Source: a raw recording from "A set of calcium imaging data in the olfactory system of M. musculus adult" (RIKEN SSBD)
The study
In vivo two-photon GCaMP imaging (Olympus FV1000) of the adult mouse olfactory system, from sensory neurons to mitral/tufted cells, comparing activity during nasal airflow and during odors at several dilutions.

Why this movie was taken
It is one of many strip recordings, scanned at about 28 Hz to follow single sniff cycles. A tracheotomized mouse receives artificial sniffing (one cycle per 0.6 s, inferred) and valeraldehyde 1:100 (inferred from the file label) for 12 s. Onset at about 55 s is inferred from signal timing in sampled trials of the series, so the end would be near 67 s; neither is recorded, and there is no breathing trace. GCaMP3 reports calcium in mitral/tufted cells (probably dendrites in glomeruli, inferred). Both panels show the same 473 x 24 µm strip, 0.66 µm per displayed pixel. Top: fluorescence, lightly smoothed. Bottom: dF/F against the 48-53 s mean, 4 µm blur; black no change, red, yellow, white increasing rises, blue, cyan decreases. Frames are 0.109 s apart, each a mean of 3 scans, covering 48.0-75.8 s of an 81 s recording. Motion and bleaching are uncorrected; detector offset is not subtracted.

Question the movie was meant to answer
Does calcium signal in this strip change around odor exposure or with the sniff cycle, and if so where and when?

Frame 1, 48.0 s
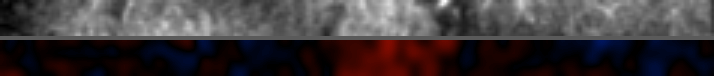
The strip crosses the surface of the olfactory bulb, probably through several glomeruli, where sensory axons carrying one receptor type release glutamate onto the apical tufts of mitral and tufted cells. Depolarization opens calcium channels and NMDA receptors in these dendrites, and GCaMP3 brightens as calcium rises, lagging the electrical activity by a tenth of a second or more. Periglomerular and short-axon cells restrain this excitation. In other work, nasal airflow alone drives some glomeruli, about half of them in sensory-axon imaging [PMC13116878], partly because many olfactory sensory neurons are mechanosensitive, so their output can follow the sniff before any odor arrives. Here the tracheotomy separates nasal airflow from breathing, and valeraldehyde, an aldehyde, will probably test which glomeruli add an odor response to that rhythm.

Before the inferred odor onset, the bulb is not silent. A bright, densely labelled central patch, probably one glomerulus about 60 µm wide and bordered on one side by a dark gap, holds calcium about 10% above its own 48-53 s mean, while the neighbouring neuropil scatters weakly around zero. Its dendrites are therefore probably near the crest of an airflow-driven or spontaneous fluctuation. Slow drift or tissue movement could also contribute, and only repetition near 0.6 s would favour sniff coupling.

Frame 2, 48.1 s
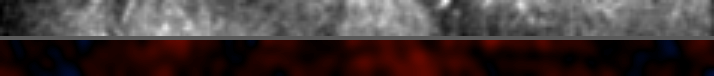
The central glomerulus keeps most of its calcium elevation, easing from about 10% to 8% above its mean, while the second large bright patch, across the dimmer neuropil on the side away from the dark gap, rises from about zero to 5%. The central patch is still the most raised part of the strip, but neuropil on both sides has now moved slightly above its mean. The central dendrites are probably just past a crest as neighbouring tufts gain a little, which could happen if glomeruli follow the airflow at different phases.

The central change is no larger than the frame-to-frame noise. The rise in the second patch is larger than that, although a faint gain shared by nearly the whole strip could include a small focus shift. The earlier suggestion that the central dendrites were near a crest is compatible with this step but not yet proven, and odor is not yet expected.

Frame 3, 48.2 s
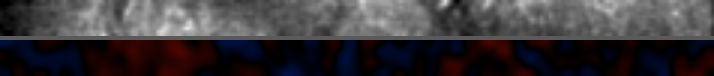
The central glomerulus gives up the rest of its small calcium elevation and now sits at or just below its pre-odor mean, so its mitral and tufted dendrites have gone from modestly raised to baseline in about 0.2 s. Much of the surrounding neuropil falls with it, by less than half as much, into a patchwork scattered around zero. The other large bright patch, across the dimmer neuropil on the side away from the dark gap and probably a second glomerulus, stays weakly raised.

Three frames of decline fit the falling half of a 0.6 s airflow cycle, and the second patch could be lagging because glomeruli often peak at different sniff phases in other work. The speed is not an objection, since GCaMP3 loses half its calcium-bound signal in about 0.13 s at body temperature in vitro [PMC4630588], although the shared part of the loss could still include a small focus shift. The dark gap has not visibly moved sideways, which does not exclude axial movement. A central rebound within the next few tenths of a second would support sniff coupling.

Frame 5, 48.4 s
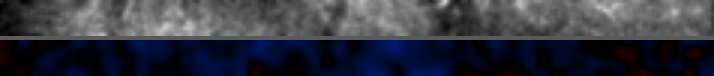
The central glomerulus's mitral and tufted dendrites sink about as far below their pre-odor calcium mean as they had been above it, near 10% at 48.3 s, and the second glomerulus follows. The central patch and the neuropil beside it dip first, within about a tenth of a second. The second patch fades to a mixture around zero over the same step, then goes about 4% negative a frame later, when the center is already turning back up. Across the dark gap, the far neuropil stays close to its mean.

A low about 0.3-0.4 s after the first elevation fits the trough of a 0.6 s airflow cycle, when sensory axons would release less glutamate and pumps and exchangers would clear dendritic calcium. The second patch's delay supports the suggested lag. A small focus shift could still contribute to the part of the dip shared by most of the strip, but it would not readily make the center fall twice as far as its neighbours and ahead of the second patch. Recovery by about 48.6 s, repeated in later cycles, would favor airflow.

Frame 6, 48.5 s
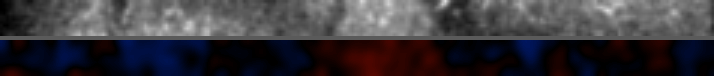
The central glomerulus regains calcium: within about 0.1 s its mitral and tufted dendrites go from slightly below their pre-odor mean to modestly above it. The rise fills the bright patch and stops near the dark gap, while the second glomerulus stays weakly negative and the neuropil beyond the gap scatters around zero. A gain that follows one glomerulus's outline suggests a shared input, probably a volley of glutamate from its convergent sensory axons as airflow resumes, boosted by excitation between its dendrites. It also makes a whole-strip focus shift a poorer explanation for this step than for the preceding dip, although local tissue movement is still possible.

This is the predicted rebound, about 0.5 s after the first elevation and so compatible with a 0.6 s cycle. A quick rise is also easier for GCaMP3 to report than a quick fall. The second glomerulus may lag or be weakly coupled, but one rebound cannot establish a rhythm.

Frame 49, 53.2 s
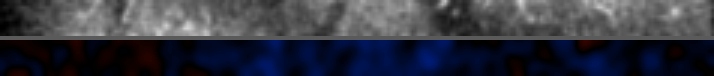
The central glomerulus has kept a steady rhythm since the first rebound, swinging from about 9% above to about 10% below its mean every 0.60 s, and now ends near the low point of another cycle. Its sensory axons are therefore probably releasing glutamate with each airflow volley, without odor. In the half second before this, the central dendrites rise first. The neuropil across the dark gap peaks about 0.1-0.2 s later, and the second glomerulus climbs from below its mean to briefly above it only as the center falls, a lag of about 0.17 s averaged over the cycles so far. That patch is now fading unevenly, much as it did around 48.4 s.

The latest crest comes seven 0.6 s cycles after the earlier rebound, and the order repeats, so sniff coupling is now the best reading. The second glomerulus both lags and swings less than half as far. Different sensory-axon latencies or local periglomerular inhibition could set the phases. Opposite changes in the two glomeruli argue against a uniform focus shift, though local movement could add a little. The resting level shows no sustained change and there is no odor-like response, as expected before odor.

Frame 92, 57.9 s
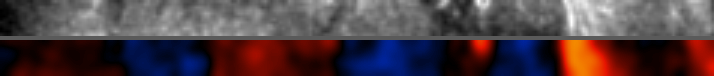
Parts of the strip have entered a strong, patterned calcium response that began sharply at about 55.1 s, the inferred valeraldehyde onset. The largest gain is in the far neuropil, where a bundle of fine processes roughly 35 µm wide, barely distinct before, climbs to about 54% above its mean within 0.3 s and to about 69% by 55.9 s; it is probably dendrites of mitral or tufted cells driven by odor-activated sensory axons. A small spot beside the dark gap also rises, as do the strip's two ends, one strongly and one weakly.

The dimmer neuropil between the two named glomeruli rises with the first volley to about 28%, with sharp borders, so it is probably a glomerulus itself, about 80 µm wide. The second glomerulus sinks gradually to 8-13% below its mean, while the central one keeps cycling between clearly below and slightly above its own. Periglomerular and short-axon inhibition could cause the drop, as could weaker sensory input.

The raised regions crest near 57.7-57.8 s, then partly fall, as they have on each 0.6 s cycle since onset, suggesting sniff modulation on a sustained response. Opposite, bordered changes around a nearly unmoved gap make movement an unlikely main cause. Before odor, the neuropil beyond the bundle rose twice by 12-15%, near 53.5 and 54.4 s, probably spontaneously.

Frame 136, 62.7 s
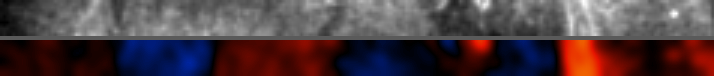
About 8 s into the inferred valeraldehyde exposure, the odor response persists but is wearing down. The process bundle stays strongly raised through a whole airflow cycle, easing to about 31% around 62.1-62.2 s and cresting near 46% at 62.4-62.6 s, where it crested near 62% at 57.7 s. The glomerulus between the two named ones keeps nearly the same timing, but its crests have fallen from about 20% to 15% and its troughs already come close to baseline. Sensory axons probably still release glutamate with each airflow volley, while sensory-neuron adaptation or growing inhibition trims the response. Only in the bundle does calcium stay well above baseline between volleys.

The central glomerulus still cycles, climbing from below its mean to about zero by 62.3 s, then sinking again, so its airflow input probably survives. The second glomerulus stays about 9% below its mean, as does neuropil just before the bundle at 3-7% below, and their 0.6 s swings have shrunk to less than half of those before odor. A lowered level that also loses its airflow rhythm favors lateral inhibition or withdrawn sensory input over uniform bleaching. In other work, suppressed calcium in these cells nearly always comes with less glutamate onto them [PMC8059884], but this movie cannot tell the two apart.

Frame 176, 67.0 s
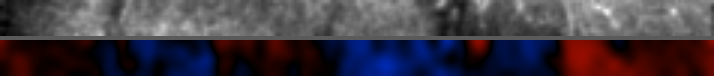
About 12 s into the inferred valeraldehyde exposure, the odor response has continued to run down. The glomerulus between the two named ones starts the cycle near its mean at 66.5 s, crests near 20% at 66.7 s and is nearly back by 67.0 s. Its troughs were already close to baseline around 62 s, so this is the same pulsing on a level that has gone on sinking, and the last crest is taller than the 9-12% of the cycles just before it. Its sensory axons probably still release glutamate with each airflow volley, while adaptation or presynaptic inhibition has worn down the response between volleys. The process bundle crests near 37% at 66.6-66.7 s, down from about 46% around 62.6 s, and ends at about 16%, its lowest level since onset, though still raised. That could be a deep trough or odor starting to leave. An oblique process beside it, visible before odor too, stands out again as the bundle dims.

The central glomerulus again climbs only to about zero, then falls about 0.1 s ahead of that neighbor. The second glomerulus and the neuropil before the bundle remain below their means, so suppression persists. Recovery over the next cycles would support odor offset.

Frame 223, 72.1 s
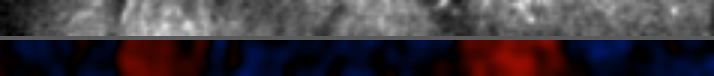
The system has left the odor state, and the odor-driven part of its calcium map has inverted. The process bundle shut off around 67 s, as inferred for valeraldehyde offset, reaching baseline by about 68.1 s. The second glomerulus and the neuropil before the bundle, both suppressed during odor, crossed above their means within 0.2 s of 67.0 s, overshot by about 16-19% near 68.5-68.6 s, and still sit about 4-14% above in this cycle, with their airflow swings largely restored. Their dendrites have probably rebounded on release from lateral inhibition, or as sensory input returned.

The bundle and the glomerulus between the two named ones now sit near or about 5% below their means. The central glomerulus still cycles, from a trough near -15% at 71.7-71.8 s to weakly above its mean at 72.0 s, but its average level is as low as during odor and has not recovered. Similar small deficits in regions with different odor responses suggest bleaching or drift as much as adapted sensory neurons.

The neuropil before the bundle, raised as a bordered patch about 70 µm wide, is probably another glomerulus. Beyond the bundle, the far neuropil and its oblique processes rose by about 24% around 67.4-68 s, as the bundle shut off, then faded. A similar rise before odor makes spontaneous activity or a local focus shift likelier there than a plain odor response.

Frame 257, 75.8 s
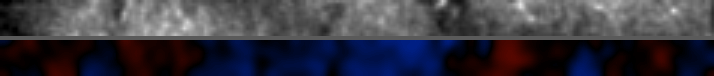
The strip is settling toward its pre-odor state about 9 s after inferred offset: the rebound is fading, but airflow still paces the dendrites. The second glomerulus is back to weak, mixed elevations averaging near zero, while the neuropil before the process bundle is still about 5% above its mean, half its earlier overshoot. At 75.7 s, six 0.6 s cycles after 72.1 s, both are weaker than then, so this is not just a phase difference. Post-inhibitory excitability or returning sensory drive has probably subsided at different rates in the two.

The central glomerulus and its neighbor lie well below their means at 75.3-75.4 s, rise by 75.6 s, then fall again. The central crest comes six cycles after its 72.0 s crest, supporting sniff coupling. Its average level is still about 7% low, and near 74.8 s most regions dip together, so bleaching, drift or a brief focus shift probably contributes alongside any loss of tonic drive.

The far neuropil crests about 10% up at 75.5-75.6 s, and oblique processes near the bundle stand out again at 75.3-75.5 s without expected odor. Spontaneous or airflow-driven calcium, or a local focus shift, could explain it.

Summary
Mitral and tufted cell dendrites gather sensory-axon glutamate in glomeruli, where local interneurons restrain it, and GCaMP3 reports the resulting calcium. Before odor (48-55 s), the central glomerulus already rises and falls by about 9% either side of its mean every 0.60 s, with smaller, later swings in its neighbors, so airflow alone probably drives it. At about 55.1 s the process bundle switches on sharply. Its crests reach about 70% between 55.8 and 57.1 s and decline to about 37% by 66.7 s, with a ripple every 0.6 s.

The glomerulus between the two named ones is also excited, pulsing with each cycle on a level that sinks toward baseline. The second glomerulus and the neuropil before the bundle fall below their means and lose more than half of their airflow swing. The bundle shuts off around 67 s and is at baseline by about 68.1 s. The suppressed regions cross above their means at 67.1-67.2 s and overshoot most near 68.6 s. By 75.8 s this rebound has faded in the second glomerulus and halved in the other.

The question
The movie answers the odor part clearly for this strip. Calcium rises in the bundle from about 55.1 to 67 s, matching the inferred 12 s exposure, while other bordered regions rise or fall (55.2-67.0 s). The step-like onset and offset make bleaching or drift unlikely as the main cause. Three sister recordings of the same strip repeat the signs, the timing and the rebound.

The sniff part is also answered well. About nine tenths of the central glomerulus's fast fluctuation is at 1.67 Hz before, during and after odor, and its swing stays near 15-19 percentage points throughout. The crest order repeats: central first, most other regions about 0.03-0.12 s later, the second glomerulus last at about 0.17 s before and after odor. The sister recordings show the same rhythm and put the center first too. With no airflow trace, crests cannot be tied to inhalation or exhalation, and small airflow-locked movement cannot be fully excluded. A no-odor control is needed to prove that valeraldehyde is the cause.

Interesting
1. Neighboring glomeruli respond with opposite sign, and the suppressed ones lose their airflow swing and then rebound (55.2-75 s). This could be lateral inhibition with post-inhibitory excitation, or lost and returning sensory input; in other work, suppressed calcium in these cells nearly always comes with reduced glutamate onto them [PMC8059884]. The pattern is certain; the mechanism is not. Imaging sensory-axon calcium or release, with and without local GABA receptor block, would separate them.

2. The bundle's response loses nearly half its size over 12 s. Regions with little odor excitation lose only a few percent, so bleaching cannot explain most of this, and receptor-neuron adaptation or growing inhibition is likelier. The later undershoot of about 5% is shared by the central glomerulus and its neighbor, so bleaching or drift may cause it. I am confident of the decline and unsure of the undershoot. A no-odor control and an inert reference dye would test this.

3. The far neuropil beyond the bundle and its oblique processes brighten in irregular waves of about 1 s, before odor (53.5, 54.4 s), at offset (67.7 s) and after (73.4, 75.5 s), not locked to the 0.6 s cycle. This could be spontaneous bursting of tufted cell dendrites or a local focus shift. My confidence is high for the waves and low for the cause. Imaging with a calcium-insensitive reference dye would separate the two.

